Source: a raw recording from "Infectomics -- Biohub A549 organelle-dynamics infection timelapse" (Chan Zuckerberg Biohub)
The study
Live A549 human lung adenocarcinoma cells carrying fluorescent reporters are filmed by light-sheet fluorescence and label-free microscopy in three conditions: uninfected, Dengue virus (MOI 5) and Zika virus (MOI 5), with 81 fields per condition, each condition in one well.

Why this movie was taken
It is one field of the uninfected control (well B2; no virus or vehicle added), collected for comparison with the infected wells; it was not chosen for any event and may be uneventful. Left panel: fluorescence, green = CAAX-mScarlet (plasma membrane), magenta = H2B-IFP (nucleus). Right panel: label-free phase of the same field, one plane. No channel reports infection. There are 11 frames, 120 min apart, from 5 h to 25 h after the other wells were infected (taking the archive's 'hours post perturbation' as the first frame); 0.260 µm per pixel. Fluorescence is a projection that may not span the cells' whole depth, reduced in size, shown at gamma 0.7 with fixed contrast; the brightest parts can saturate. Bleaching, drift and focus are not corrected. Fields of one well can overlap, so they are not independent replicates.

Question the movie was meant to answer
Without virus, how do the cells' outlines, membrane signal, nuclei, number and arrangement behave over these 20 h, and does anything change?

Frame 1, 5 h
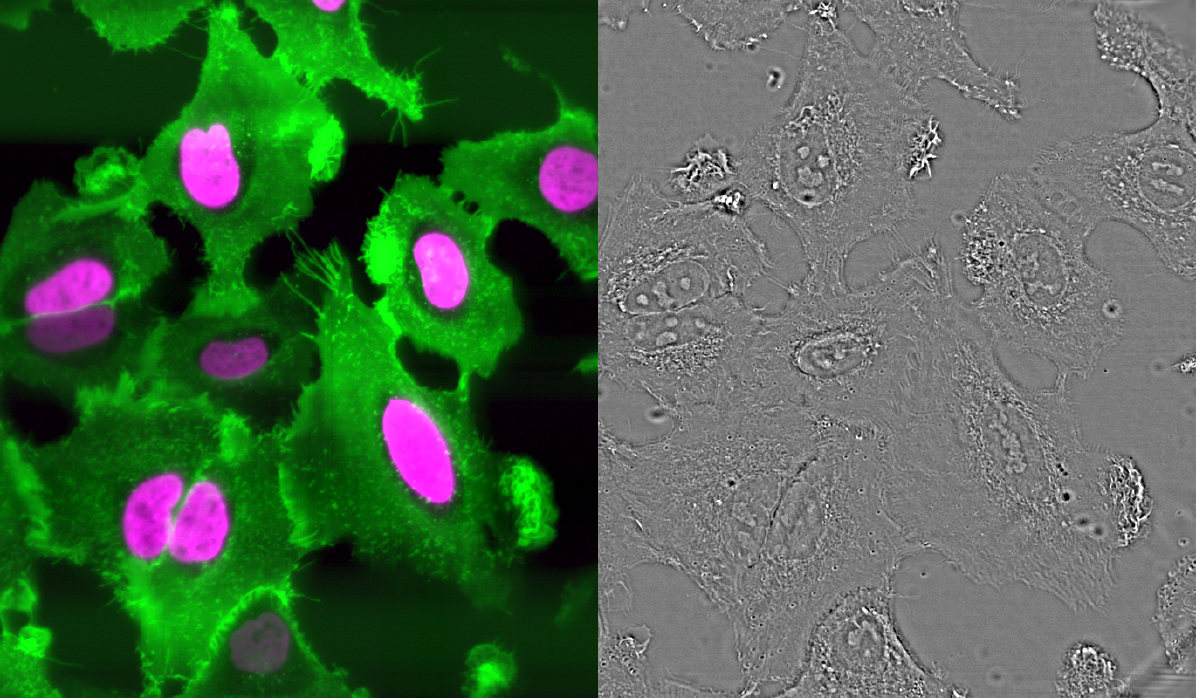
These are A549 cells, a human lung adenocarcinoma line with alveolar epithelial features, growing as a sparse, uninfected sheet. Each cell clings to the substrate through adhesions, and its actin cytoskeleton pushes out lamellipodia and filopodia and pulls in trailing edges. CAAX-mScarlet, lipid-anchored in the inner leaflet of the plasma membrane, outlines these structures; H2B-IFP sits in chromatin and would reveal mitotic condensation or fragmenting nuclei. With no virus added, this field sets the baseline for motility, division and death.

At 5 h the cells are well spread and mostly touching, with open substrate between them. About eleven nuclei are visible, all in interphase: uncondensed, several with prominent nucleoli in phase, and mostly smooth-edged, although the upper cell's nucleus is already cleft at one end. H2B level differs widely between cells, probably because reporter expression varies. Two pairs of nuclei lie pressed together along a thin membrane line. The evenly labelled lower pair may be recent sisters, whereas the left pair's unequal H2B fits neighbouring cells better.

The elongated central cell bears a fan of fine membrane processes at its narrow end; one frame cannot tell advancing filopodia from retraction fibres. Several compact, membrane-rich, rough patches, some with no nucleus, sit on or beside cells and could be dense ruffles or cell remnants.

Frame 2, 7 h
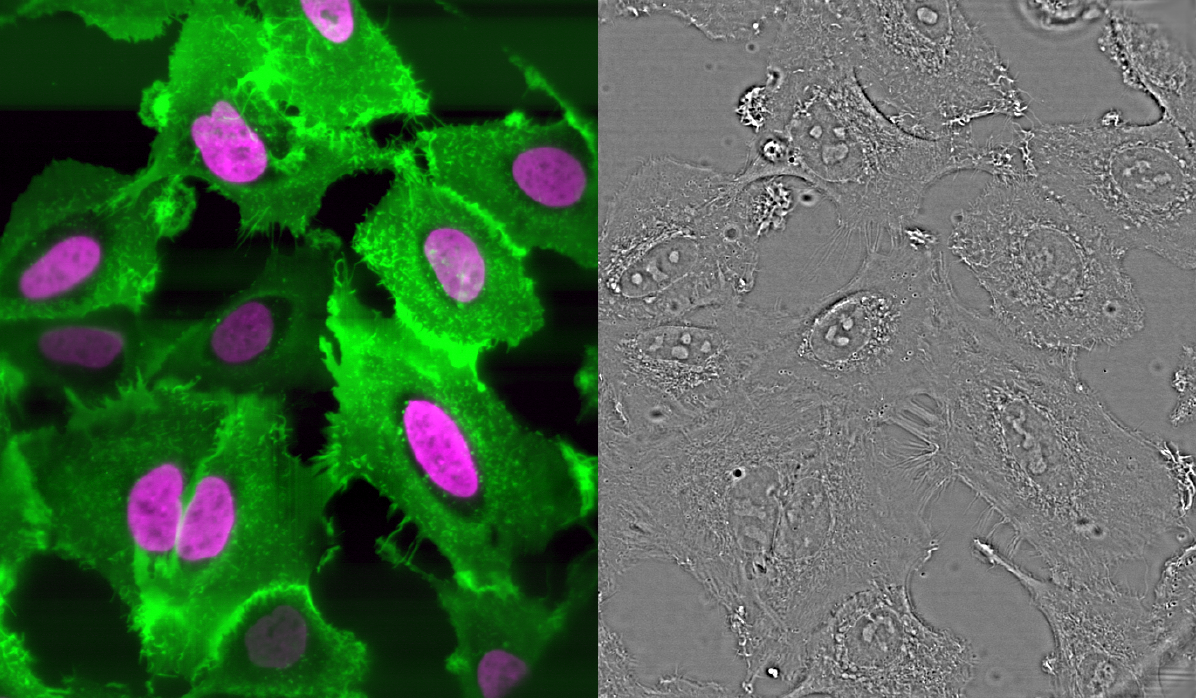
The sheet is rearranging by migration, with cells trading contacts as they protrude and retract. The left pair has separated into one strong and one weak H2B nucleus, each in its own cell, which supports neighbours. The lower pair is still pressed together, so its relationship stays open.

The upper cell has pulled in the tail that reached its dim neighbour, leaving fine processes along the withdrawn edge, probably retraction fibres. The elongated cell has mostly lost its fan and closed the gap to the rounder cell above; CAAX-mScarlet is strong at that junction, where overlapping or folded membrane may add signal. The rounder cell's dense side patch has dispersed into short surface projections, so that patch was probably dynamic ruffled membrane, not a remnant.

A twelfth nucleus has come into view with a cell at the lower edge, apparently by migration. H2B is dimmer in several nuclei, possibly bleaching or focus. No mitotic or fragmented chromatin is visible, though two-hour gaps could miss a division.

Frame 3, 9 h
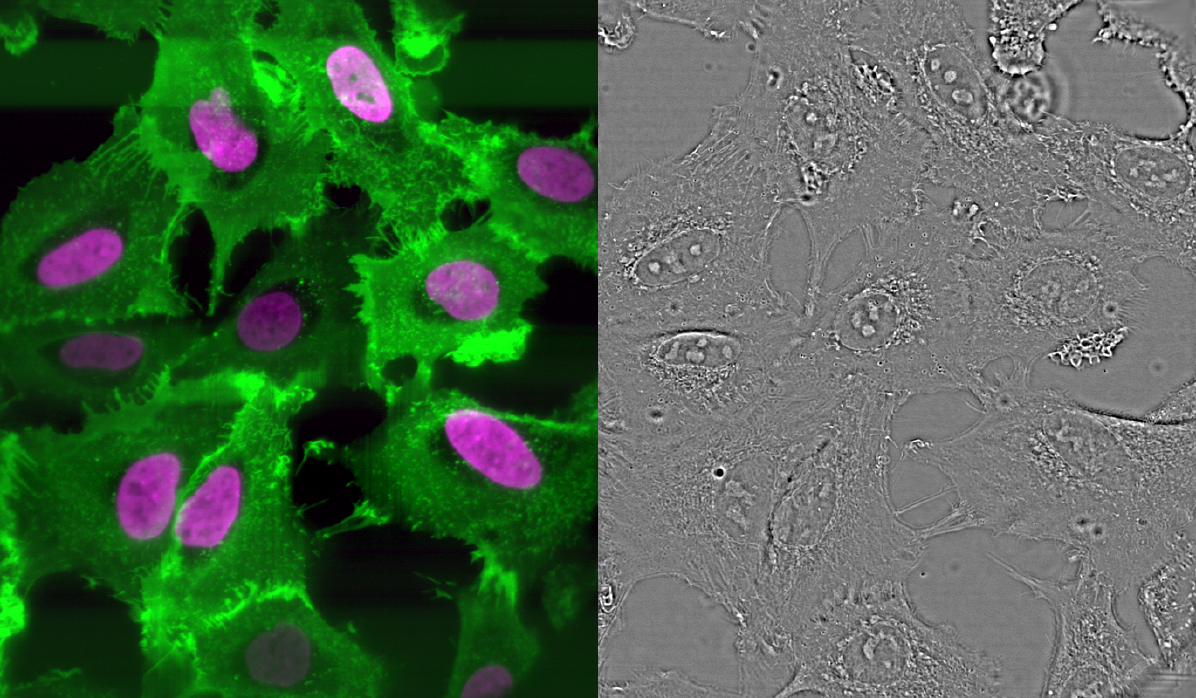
The cells are remodelling the sheet by breaking one contact while closing another. The elongated cell has withdrawn its broad leading region from the rounder cell above, its nucleus turning and shifting away; a narrow bridge still joins them, and thin strands cross the opened substrate, probably retraction fibres held by remaining adhesions. Actomyosin contraction probably pulled that edge in.

Where the overlap was, a dense, membrane-rich, rough patch now lies along the rounder cell's freed margin. It appeared within two hours and could be a folded ruffle raised there, or a separate piece of cell that moved in, since similar rough, membrane-rich material sat across the open substrate at 7 h. The patches beside the upper-left cells have gone, while another lies between the upper and top cells, so these structures either turn over or move within hours.

The top cell's nucleus has advanced fully into view, and its body, covered in short projections, now touches the upper-right and rounder cells. In the lower pair, a stronger CAAX-mScarlet boundary and different surface textures now favour two separate cells, though not necessarily sisters. The upper cell's nucleus remains irregularly lobed but not fragmented; no mitosis is visible.

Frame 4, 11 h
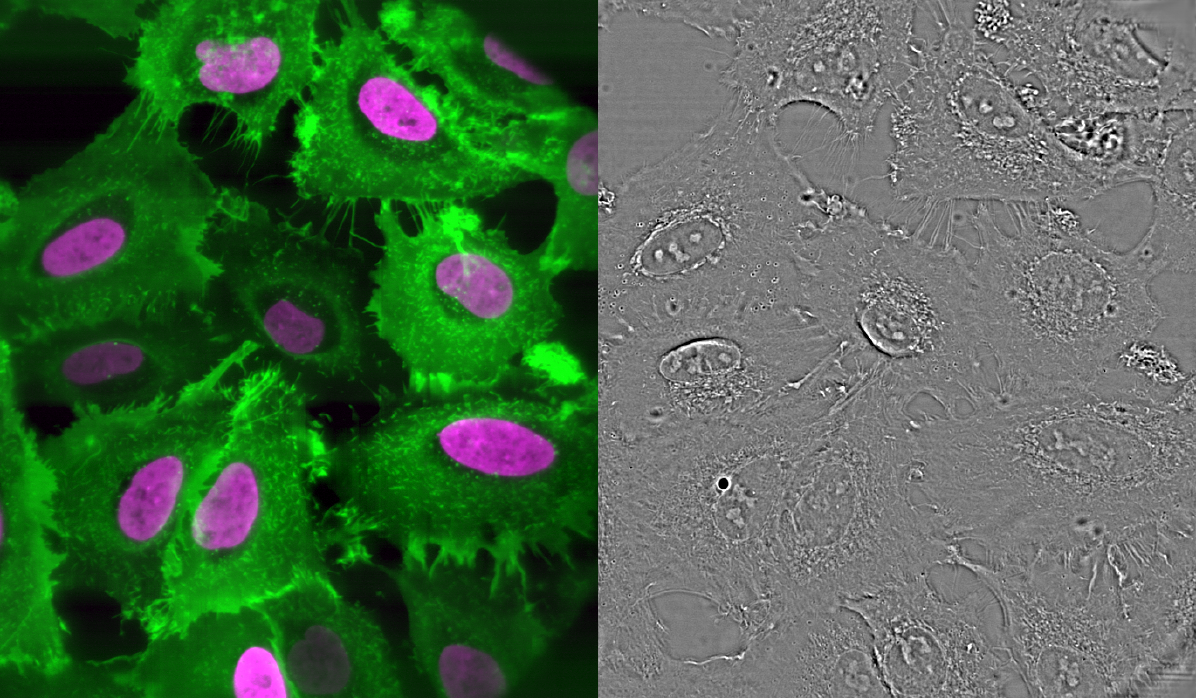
The upper cells are crawling in different directions and pulling their shared contacts apart, while cells below spread into open ground. The upper-left cell has migrated about 18 µm away from the centre and withdrawn its tail; the top cell has moved about 12 µm inward. Long CAAX-mScarlet fibres span the gaps behind both cells' edges, probably retraction fibres still held by adhesions. The left nuclei barely move, so this is migration, not stage drift.

The elongated cell has turned again and spread over the bare substrate below it, with a spiky margin that probably marks new protrusion.

The rounder cell's dense patch, or a similar one, now lies beyond its margin, roughly 17 µm from where it was, while the cell's nucleus moved only about 3 µm. That favours a separate body, such as shed membrane or a cell remnant, over a ruffle of this cell. A new membrane-rich patch tops the cell, with a stalk reaching over the nucleus.

The lobed nucleus of the upper-left cell is now bean-shaped but intact. New nuclei at the borders appear to have migrated in; the strong lower one is unlikely to be a fresh sister of its much dimmer neighbour. No mitosis or death is visible.

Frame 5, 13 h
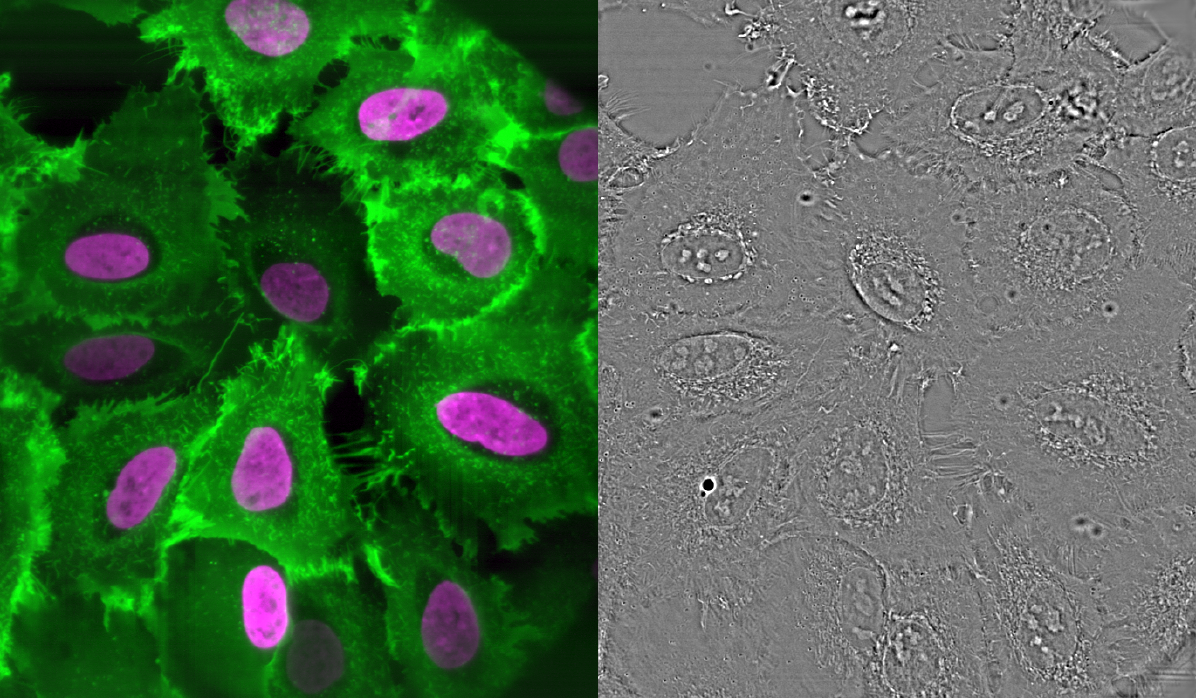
The cells are mostly closing gaps in this interval, crawling and spreading until their edges meet. The elongated cell has spread upward to meet the rounder cell above, whose right and lower borders now carry a strong CAAX-mScarlet rim. Overlapping or folded membrane probably adds signal there. Its spiky lower margin is shorter and more lobed, so that protrusion was not sustained. Parallel strands span the remaining gap to the lower-pair cell and could be retraction fibres or cell-cell bridges.

The lower-pair nuclei have moved clearly apart across their membrane boundary, further supporting two separate cells. Below them, the cell with the strong nucleus has moved in and largely filled the bare substrate.

The dense patch beyond the rounder cell is gone, and the stalked patch on top is reduced to a small ring. Detachment, uptake, resorption or, for the outer patch, movement out of the field could explain this.

The upper-left cell has moved farther outward, and its formerly lobed nucleus now has a smooth oval outline, while the top cell has stayed near its inward position. The rounder cell's nucleus is now notched. Interphase nuclei here therefore gain and lose indentations within two hours, suggesting reversible deformation. No mitotic or fragmented chromatin is visible.

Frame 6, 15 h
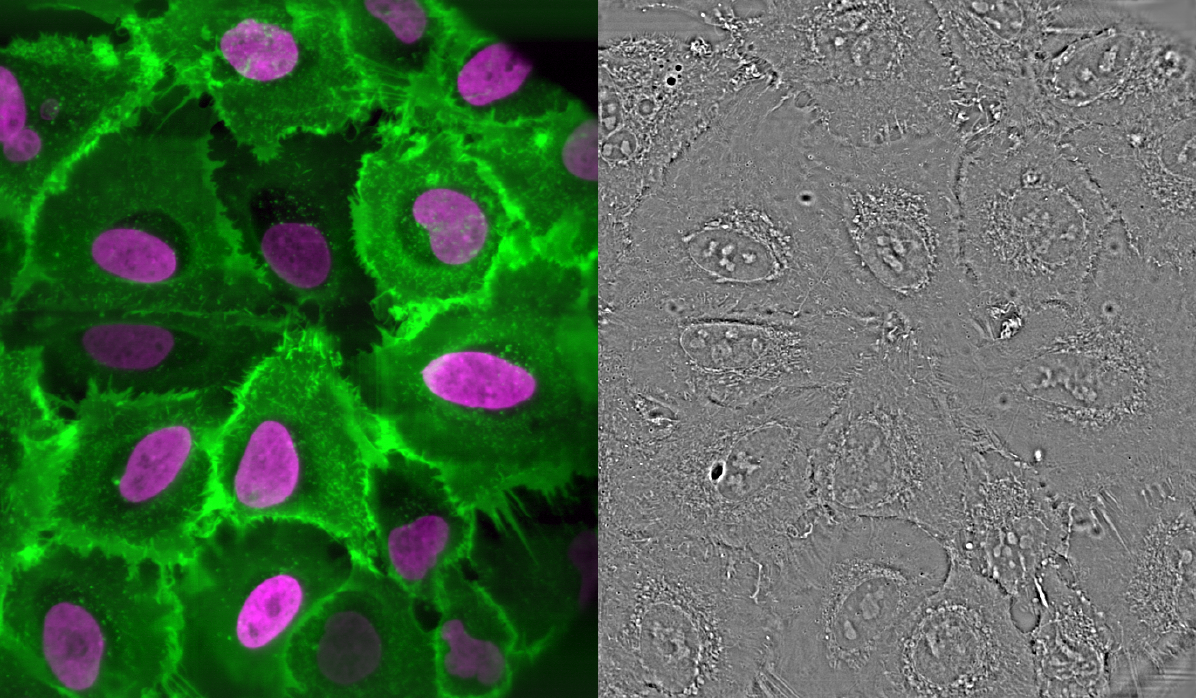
The cells continue to close gaps, and one has probably divided. Where a single oval nucleus lay at the lower right, two smaller, irregular nuclei with similar H2B now sit on either side of its old position, in compact adjoining cells rimmed with CAAX-mScarlet. This fits a mother that rounded, divided and left daughters still respreading between frames. Mitosis itself went unseen, so an incoming neighbour remains possible.

The large right cell now meets the lower-pair cell along a bright membrane junction, replacing the gap and its strands; those strands may have been early contacts rather than only retraction fibres. A new dense membrane patch has formed where the large cell meets the rounder cell, whose nucleus remains deeply notched but intact.

The upper-right cell appears to have migrated outward, and another cell has entered at lower left. At the left edge, a cell has a lobed nucleus and a small separate H2B body, perhaps a micronucleus; the cell remains spread, so death is not evident.

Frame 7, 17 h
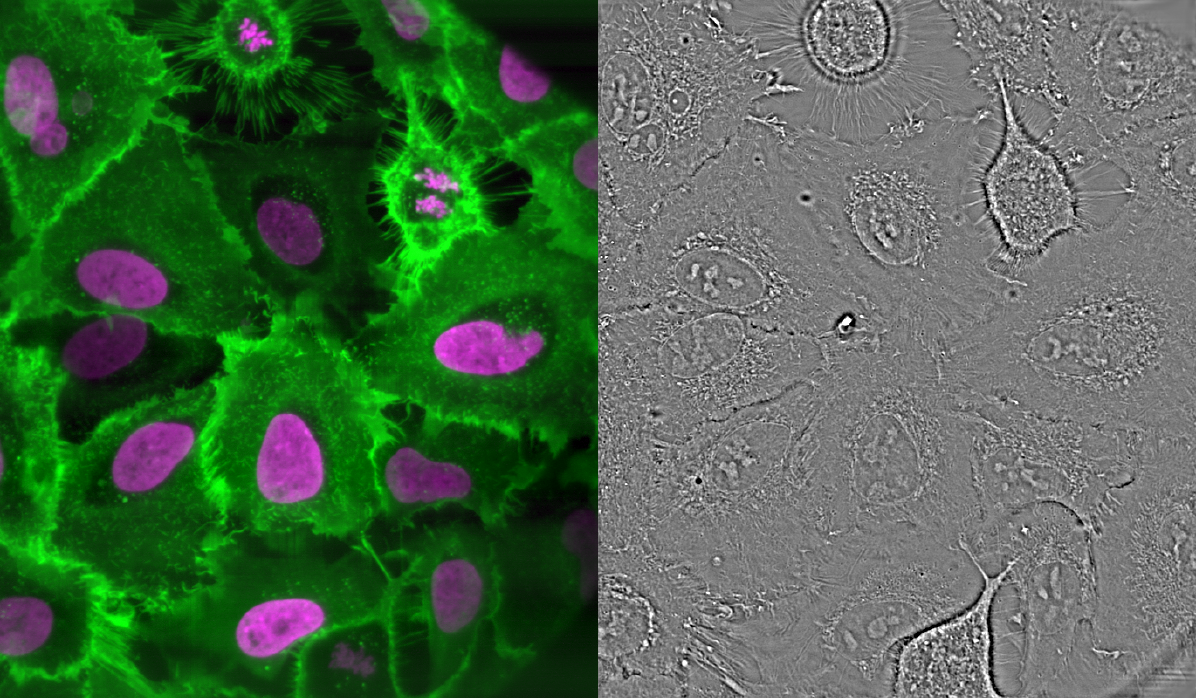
Three cells are now in mitosis, the first directly seen here, so this uninfected sheet is still proliferating. The cell whose nucleus was lobed until 11 h, now at the top, has rounded up with condensed, clumped H2B, fitting prometaphase or early metaphase. The rounder cell's notched nucleus has given way to two condensed masses separated along the cell's long axis, most likely anaphase, with no furrow yet visible. The dim lower cell has contracted around irregular, patchy H2B and probably is also in mitosis.

Rounding probably reflects adhesion disassembly and rising cortical tension; in other adherent cells, the retraction fibres left behind guide spindle orientation and respreading (PMC7614879). Here, CAAX-mScarlet fibres radiate from the two upper mitotic cells across newly opened gaps.

The suspected daughters at lower right have spread, with nucleoli and similar H2B; their nuclei are still about 31 µm apart, one now smooth and the other pinched in the middle. This supports division without proving it. The large right cell's nucleus is newly indented beside a cluster of membrane puncta, perhaps pressed by organelles. The left-edge cell's small H2B body persists without signs of death.

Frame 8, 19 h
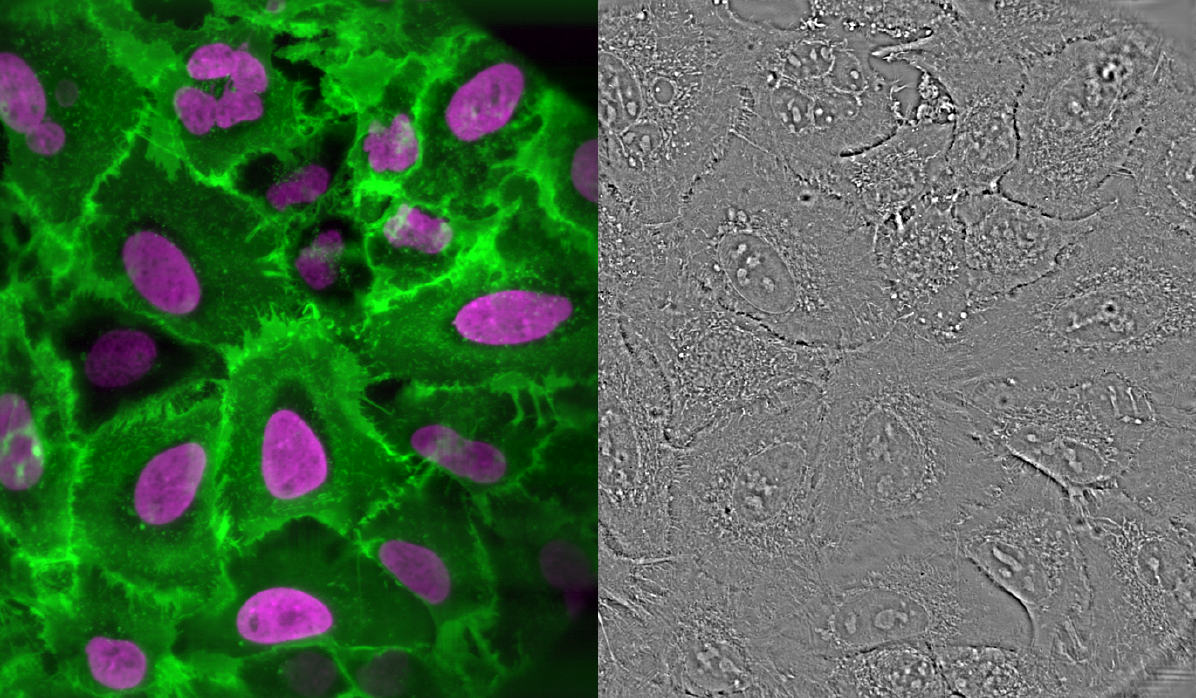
Mitosis is giving way to daughter-cell respreading, although one cell has probably exited abnormally. The anaphase cell now has two compact, irregular nuclei on either side of a CAAX-mScarlet boundary, supporting completed cleavage. The dim lower cell has likewise been replaced by two similarly dim nuclei in adjoining compact cells, confirming my tentative mitotic reading. The spread, weakly labelled central cell has also given way to two small dim nuclei, so it probably rounded, divided and began respreading unseen between frames.

The top cell, condensed at 17 h, has flattened around a large horseshoe-shaped, multilobed nucleus, with nucleoli visible again and no membrane boundary across it. Mitotic slippage or failed cytokinesis, producing a polyploid cell, would fit; closely apposed daughter nuclei remain possible.

Radiating retraction fibres have largely gone as cells refilled the gaps. The large right cell's nucleus is smooth again, so its indentation was reversible. No death is evident.

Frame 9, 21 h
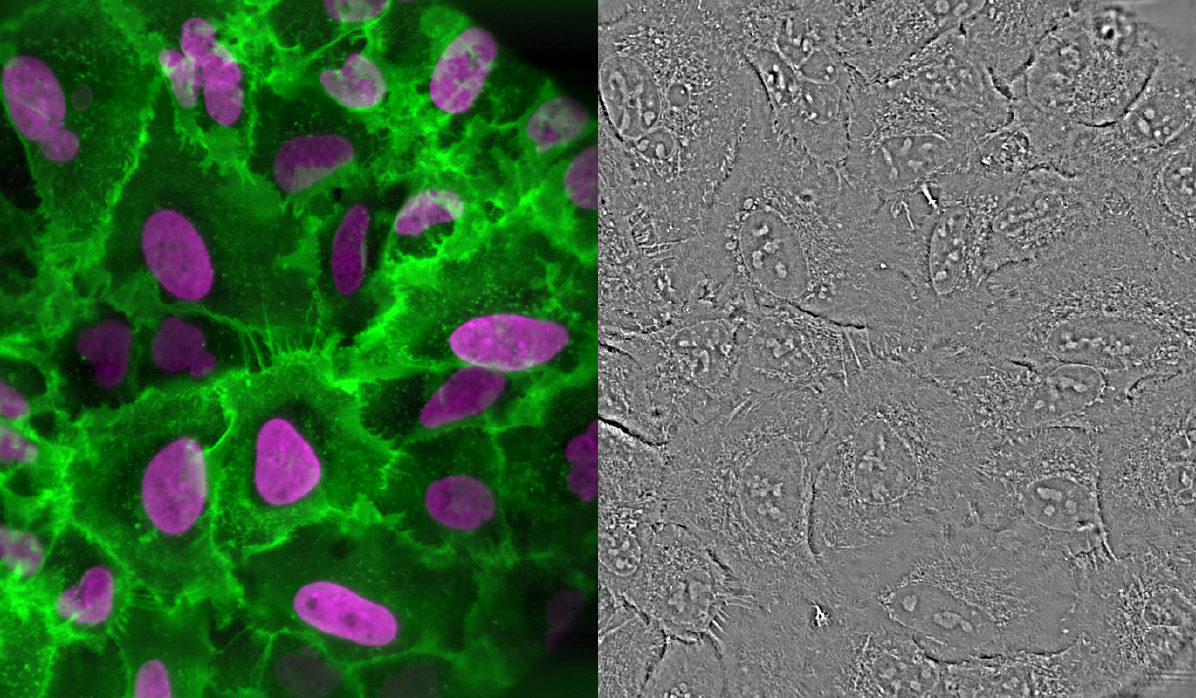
The recently divided cells are returning to interphase, and the sheet is tightening as daughters respread. Both central dim daughters now have larger, smoother nuclei with clear nucleoli and flatter bodies, strongly supporting the unseen division. The former anaphase pair's nuclei have moved from about 23 to 38 µm apart and show nucleoli, but one is still notched and the other crescent-shaped, so nuclear shape is recovering more slowly there.

The dim cell left of centre probably divided too: two similarly faint nuclei replace its single one, both irregular. At the left edge, two smaller nuclei across a CAAX-mScarlet boundary likewise replace one. Mitosis was missed in both, so migrating neighbours are possible.

The top cell's horseshoe has closed into about four tightly packed lobes or nuclei, with nucleoli in phase and no clear membrane boundary between them. That strengthens slippage or failed cytokinesis, although overlap with a neighbour is possible. Another multilobed nucleus is partly in view at the right edge.

The upper-left cell at the field's edge has two extra chromatin bodies. One is a large lobe or second small nucleus pressed against the main nucleus, with nucleoli. The other is a small, faint H2B body that remains separate and still fits a micronucleus.

Parallel CAAX-mScarlet strands span the central junction, probably retraction fibres or bridging filopodia. No death is evident.

